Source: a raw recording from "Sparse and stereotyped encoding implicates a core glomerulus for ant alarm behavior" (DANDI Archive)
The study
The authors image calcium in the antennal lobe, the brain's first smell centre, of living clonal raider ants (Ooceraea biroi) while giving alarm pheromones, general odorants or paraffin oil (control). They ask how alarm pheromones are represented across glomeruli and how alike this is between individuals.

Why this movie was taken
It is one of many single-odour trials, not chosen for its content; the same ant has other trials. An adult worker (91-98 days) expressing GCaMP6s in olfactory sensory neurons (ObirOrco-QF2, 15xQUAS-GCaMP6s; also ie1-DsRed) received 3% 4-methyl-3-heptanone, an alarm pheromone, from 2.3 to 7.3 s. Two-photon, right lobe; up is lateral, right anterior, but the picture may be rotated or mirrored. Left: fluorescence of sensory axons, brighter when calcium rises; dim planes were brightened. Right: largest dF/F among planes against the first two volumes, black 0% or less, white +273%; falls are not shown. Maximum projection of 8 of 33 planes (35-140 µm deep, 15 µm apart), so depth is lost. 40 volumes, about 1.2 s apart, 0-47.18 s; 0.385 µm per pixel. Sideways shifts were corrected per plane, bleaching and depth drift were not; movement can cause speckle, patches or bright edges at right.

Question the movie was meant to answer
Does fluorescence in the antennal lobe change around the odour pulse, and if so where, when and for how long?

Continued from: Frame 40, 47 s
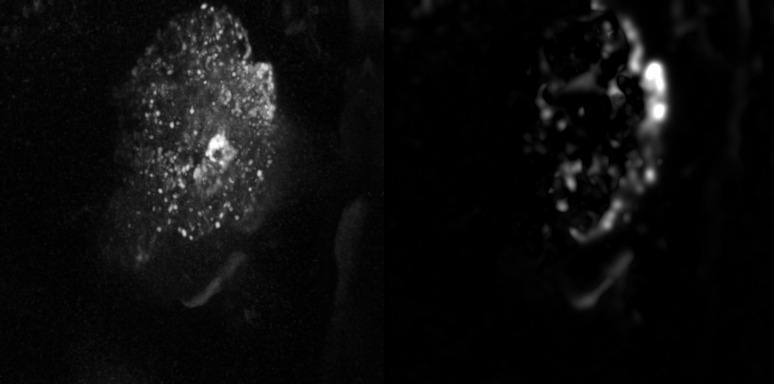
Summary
Olfactory sensory neurons carry odour signals from the antenna into the antennal lobe. When their receptor-Orco channels open, the neurons fire, calcium enters their terminals and GCaMP6s brightens, so this movie shows sensory input, not the lobe's output. At 0-2.4 s the lobe was at rest, with one ring-shaped territory already very bright. A compact lateral, posterior patch rose by 4.8 s, during the pheromone pulse, peaked near 60% as the pulse ended, and faded to rest by about 39 s, hidden only while the lobe moved at 21-23 s. A second patch, in the core of the ring's dimmer neighbour, became compact by about 8.5 s, peaked near 12 s and was gone by 41 s. Both are probably input to one or a few glomeruli. Other weak rises began later or fluctuated with tissue position, including along the anterior territory's inner border. The strongest rises came at 22-23 s and 46-47 s, when the lobe visibly shifted. At 23-24 s they collapsed as the tissue returned, so displacement probably caused most of them. No broad recruitment appeared, in keeping with sparse responses reported for older ants (PMC11265976).

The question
Fluorescence does change around the pulse, in very few places. The best case is the lateral, posterior patch: absent at 3.6 s, about 43% at 4.8 s, 58% at 7-8.5 s, 37-45% at 12-18 s, about 20% at 24-27 s and 3% by 39 s, a slow decline with a time constant near 15 s. Nearby puncta stayed in place at onset, so calcium is likelier than displacement. The dimmer neighbour's patch reached about 40% at 7.3 s and 60-70% at 8.5-12 s, then fell unevenly; movement makes its course less certain. Both places also rose after onset in two other trials of this pheromone in this ant, at 3% and 12%, though weakly for the second patch in the 3% repeat, and a lateral, posterior patch rose by 4.8 s in another ant. No paraffin oil trial was available for comparison. The large rises at 22-23 and 46-47 s are probably movement. Most of the lobe shows no clear rise during the pulse, but decreases and unshown planes remain untested.

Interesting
1. The brain moves in two ways: small, recurring changes below the lobe, and large shifts at 21-23 s and 46-47 s. Haemolymph pumping or muscle contraction could drive them, and alarm could add to them. The movement is clear; its cause is a guess. Filming muscles while imaging DsRed, if its signal suffices, during pheromone and paraffin oil trials would test this.

2. The sensory signal far outlasts the 5 s pulse, longer than GCaMP6s decay alone should allow. Odour lingering on the antenna, continued firing or slow calcium clearance could sustain it. The slow fall is clear in the lateral, posterior patch; its cause is unknown. Recording from the antenna while measuring odour at its surface would separate these.

3. The anterior territory's inner border rises repeatedly, first at 2.4-3.6 s, before a clear response elsewhere, and most at 42-44 s. Its loop vanished with the shift at 46 s, so a displaced edge is likelier than spontaneous firing; my confidence is moderate. Faster volumetric imaging with three-dimensional registration, before and after antennal nerve block, would test it.

